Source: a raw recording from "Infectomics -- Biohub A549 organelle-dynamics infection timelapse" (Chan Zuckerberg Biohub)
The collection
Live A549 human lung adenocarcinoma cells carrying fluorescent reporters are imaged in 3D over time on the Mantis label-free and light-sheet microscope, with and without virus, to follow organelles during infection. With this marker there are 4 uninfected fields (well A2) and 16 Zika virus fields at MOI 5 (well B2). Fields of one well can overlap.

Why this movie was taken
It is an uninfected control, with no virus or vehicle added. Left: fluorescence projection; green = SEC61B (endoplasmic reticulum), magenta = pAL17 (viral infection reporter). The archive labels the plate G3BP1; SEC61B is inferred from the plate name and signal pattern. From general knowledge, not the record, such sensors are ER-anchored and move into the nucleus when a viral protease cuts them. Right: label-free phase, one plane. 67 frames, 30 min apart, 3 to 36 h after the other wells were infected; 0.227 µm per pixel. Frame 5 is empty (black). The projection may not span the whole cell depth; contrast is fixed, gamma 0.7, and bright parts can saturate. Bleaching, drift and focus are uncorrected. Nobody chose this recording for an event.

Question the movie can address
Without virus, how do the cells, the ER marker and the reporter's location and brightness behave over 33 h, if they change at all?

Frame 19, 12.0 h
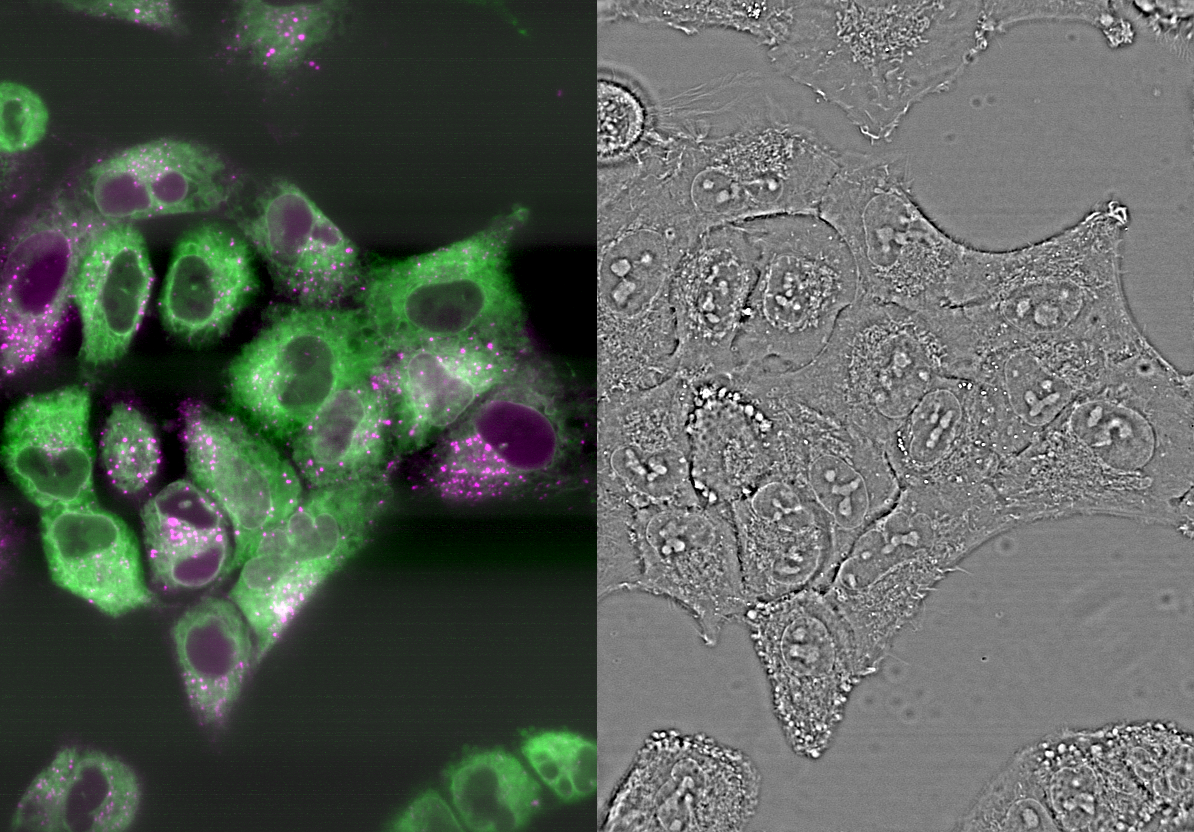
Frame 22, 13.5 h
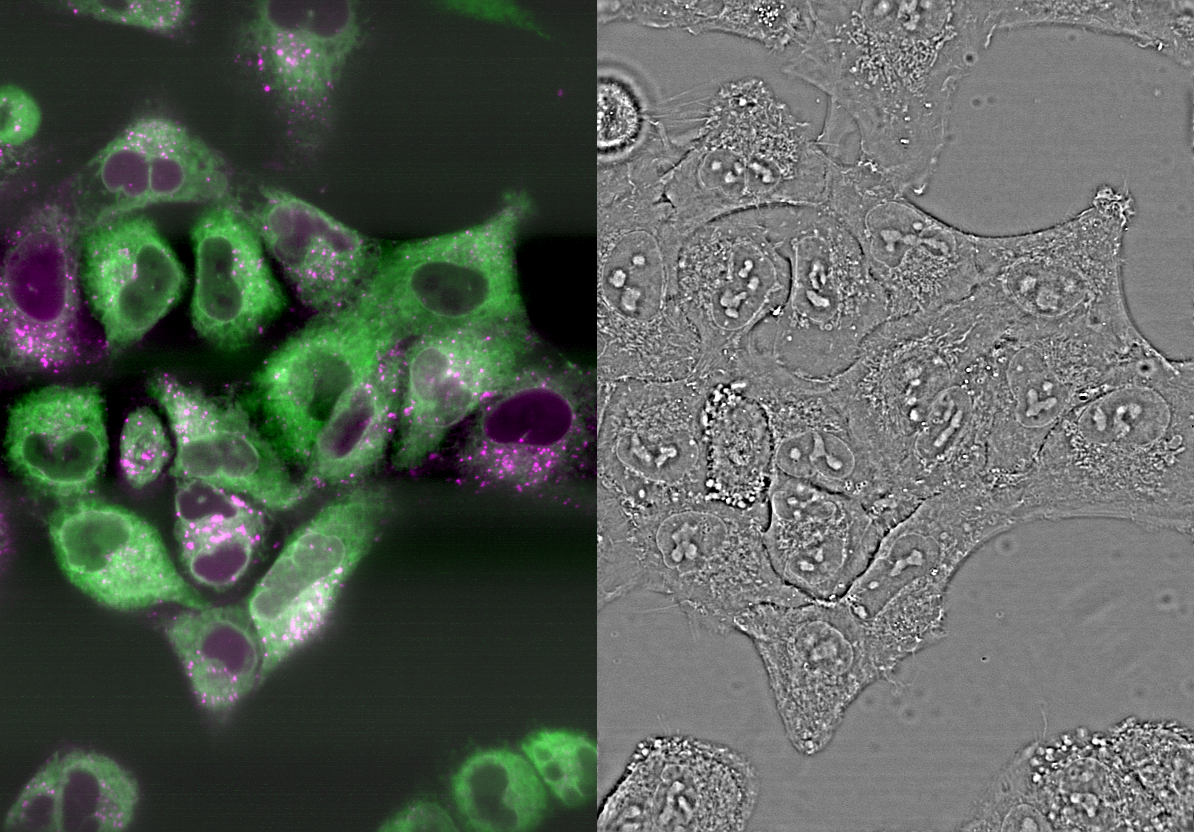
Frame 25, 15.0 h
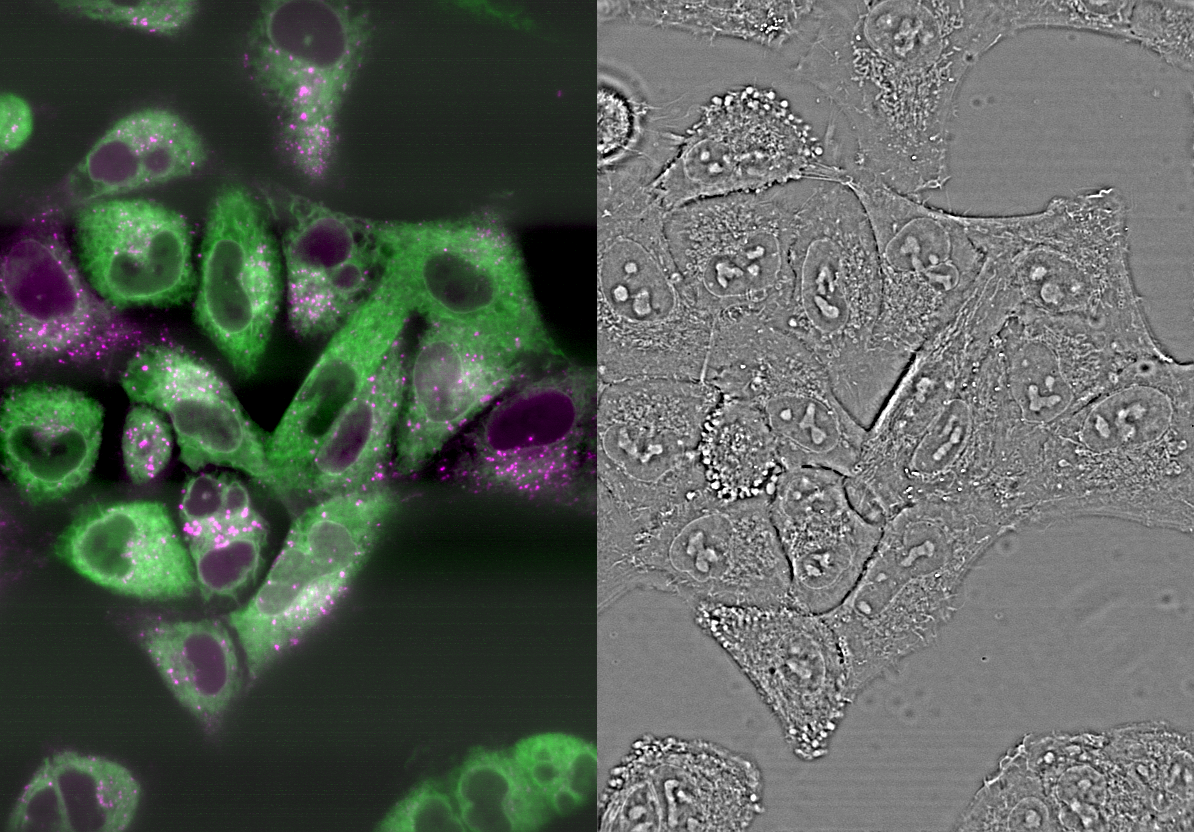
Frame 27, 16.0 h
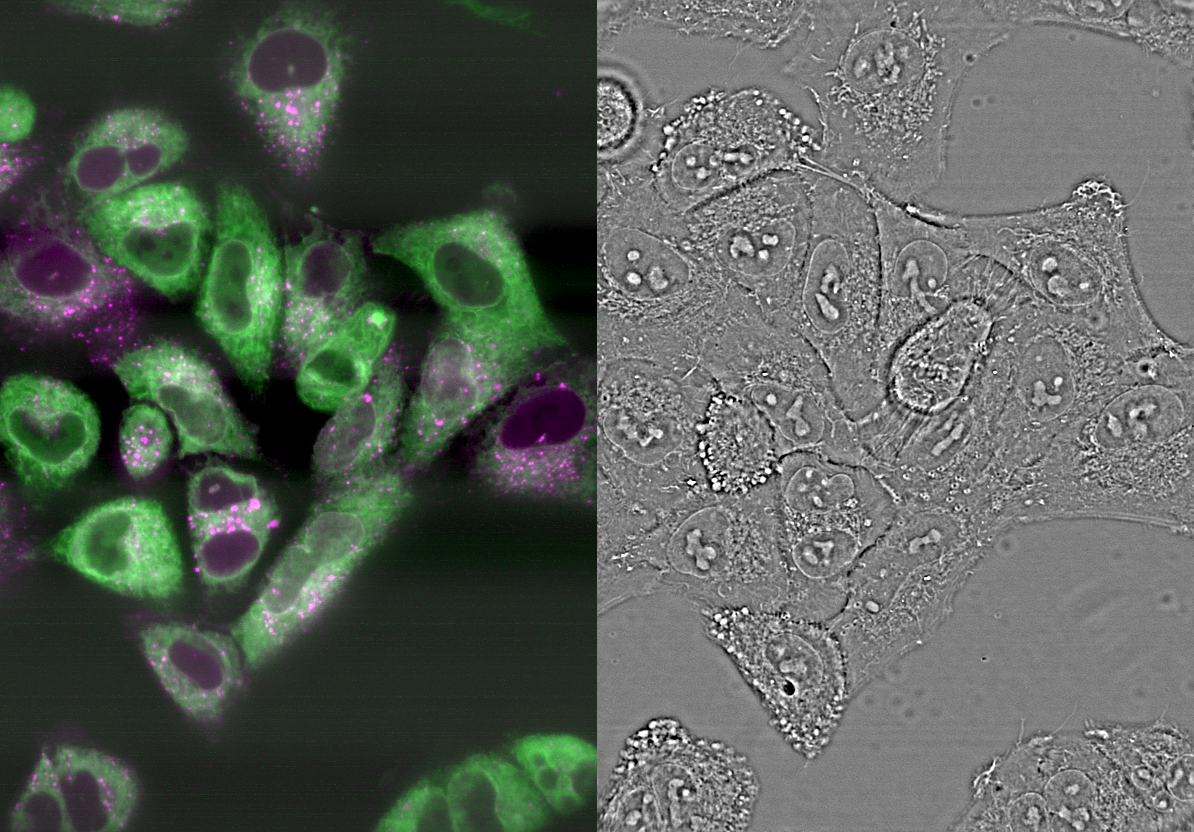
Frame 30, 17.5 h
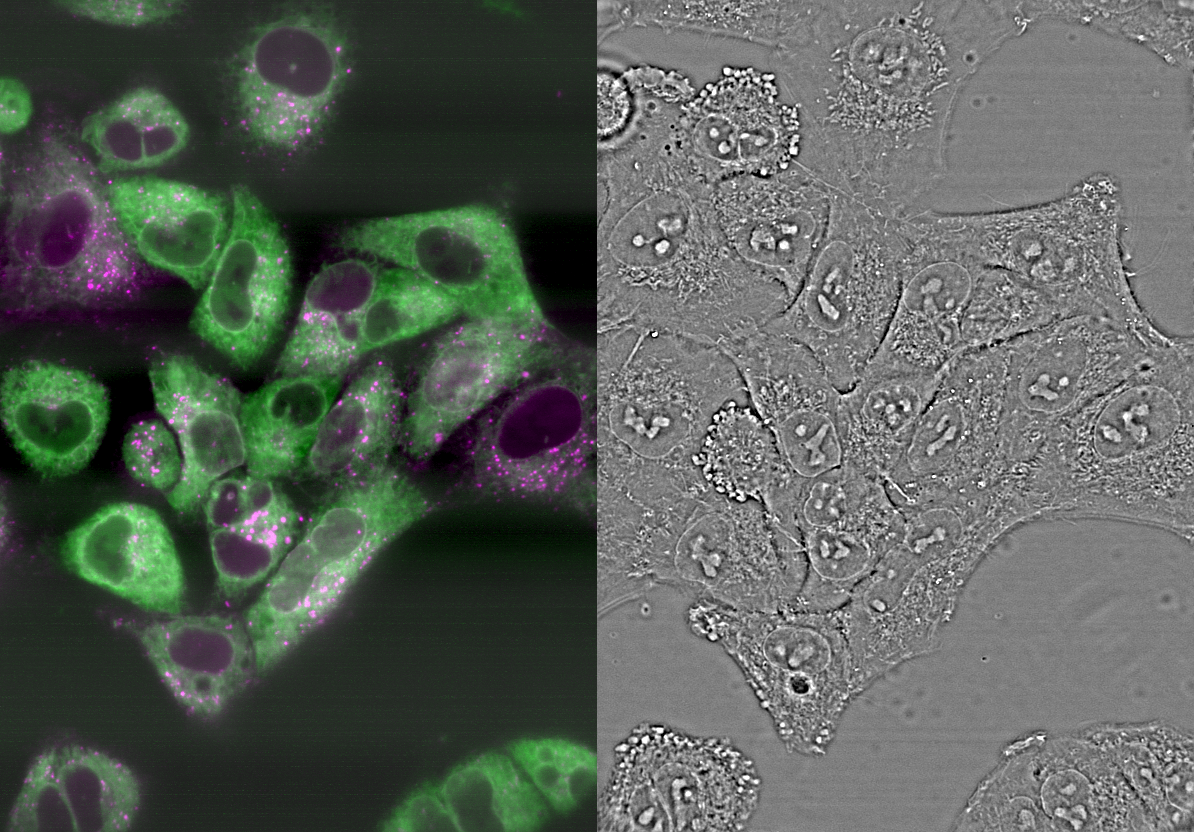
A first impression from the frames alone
Abnormal-division product loses its nuclear reporter pool in interphase while its ER marker becomes prominent. Seen: at 12-14 h its nuclei hold diffuse reporter comparable by eye to the tapered cell's nucleus, and large reporter puncta fill the cleft. By 28-30 h its nuclei look almost empty and its puncta are fewer, while SEC61B forms a bright ER. The tapered cell, in nearly the same rows at 30 h, still has a clear nuclear pool, so row background and uniform bleaching do not easily explain the difference. The notes report only stable nuclear pools and general dimming. Inference: expression of the two reporters diverged, perhaps through silencing or loss of the chromosome carrying the reporter in the faulty mitosis. Nuclear pools may therefore be erased without envelope breakdown.

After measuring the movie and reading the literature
Misdivided cell's nuclear reporter fades, ER marker stays
In one uninfected cell left with several nuclei by a faulty division, an infection sensor faded from the nuclei by roughly three-quarters to nine-tenths over about a day while its ER label held steady; the cause is untested, and seven comparison cells faded less or not at all.

First, what could not be tested or went against the claim. No DNA, RNA or reporter half-life can be measured here, so the proposed silencing or chromosome loss is untested. A second faulty division in the same field kept its nuclear pool (73 to 93 and back). The size of the loss depends on how background is removed, and the claimed rise in ER marker does not hold.

What is seen concerns one cell. It leaves an abnormal mitosis with two large nuclei, one lobed, and is followed to the end by an inclusion that persists in one nucleus. Its nuclear reporter falls gradually. With green light inside the nucleus as the gauge, it goes from 131 to about 10 (automated 127 to 11); with the local minimum as background, from 163 to 42. So the loss is about 74 to 90%. The tapered cell loses about 40% by the first method and 22-31% by the second. Of 8 cells with a clear starting pool in three fields, only this one lost at least 70%; the other seven lost 0-57%. Punctate signal falls elevenfold while the field's spot count halves.

The two markers do diverge. From 14.5 h SEC61B in this cell is nearly steady, then eases, while that of the tapered cell falls by more than half. But reporter in the ER remains, at about half its early level and close to the tapered cell's at the end. The soluble nuclear pool and puncta are what go, so either less reporter was made or less was released from the ER.

A small sister body with no visible nucleus lost its diffuse reporter faster than SEC61B. This suggests turnover alone could clear a pool in hours, but the body spreads, its masks leak and its background is clipped.

Could the imaging have made this? The projection may not span the cell, the rounded cell flattens after division, and dark rows are clipped to zero; these can distort the amount, especially early. They do not readily explain continued loss from 17.5 to 29 h at roughly constant nuclear area with stable nuclear green and a same-row control.

I put reduced supply at about 40%, ordinary variation with general dimming at 30%, changed release at 20%. The nearest paper read, PMC10322708, shows expression loss after micronucleation; FlavER (PMC9640912) follows infection-driven increase. Left as new is a single descriptive case, useful mainly as a warning that this sensor's nuclear baseline can drift in an uninfected cell.

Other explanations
1. Ordinary cell-to-cell variation plus field-wide dimming, this cell being the extreme, about 0.3. For: most comparison cells dim too (-27 to -57% in 5 of the 7, by local minimum for the tracked ones), including a large cell that did not divide while tracked (79->35; -46% by local minimum). Against: 1 of 8 stands out by both backgrounds.
2. Less release of soluble reporter from the ER form, or a mitotic/stress pool that decays, about 0.2. For: nuclear pool and puncta fall more than ER reporter. Against: the mother's nucleus already held signal (79-103, clipped rows); other divided cells keep theirs.
3. Mainly optical: flattening after mitosis, projection depth, out-of-focus light, bleaching, about 0.1. For: cell was rounded at f17 and flattens. Against: same-row control, stable nuclear G, and loss continuing from f30 to f53 with nuclear area 1,150-1,700 px.
4. Cell swap or overlay, below 0.03.
Chromosome loss or silencing from the faulty mitosis is a subset of the best guess, about 0.1.

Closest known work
PMC10322708 (passages read) is nearest: mitotic errors followed by loss of expression, including a live single-locus reporter. Differs: nascent RNA and sequencing of micronuclear chromosomes in RPE-1/U2OS; no fading protein pool in large nuclei.
PMC9640912 (passages read; FlavER): ER-anchored, protease-released nuclear reporter with an ER marker; mock cells reported without nuclear translocation. Differs: different construct and U2OS cells; follows infection-driven rise, not loss of a basal nuclear pool.
PMC10322720 (abstract only): chromatin changes from transit in micronuclei. PMC5554207, PMC3484669 (abstracts only): transgene silencing and variegation.
Left as new: one descriptive case of a basal nuclear sensor pool fading in interphase in an uninfected cell while the ER marker holds.

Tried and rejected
Row banding and uniform bleaching as sufficient causes: rejected by the same-row control and stable nuclear green. Overlay or swap: rejected. Complete reporter shutdown: rejected, ER reporter remains. A real SEC61B increase: dropped, since the low early values come from leaking masks. Faulty mitosis as a general cause: not supported. Fragment as a quantitative no-synthesis control: downgraded, masks leak. Elongated and green cells as quantitative controls: unreliable segmentation and over-subtraction. Automated tracking yields 11 tracks in four fields, too few for a rate.

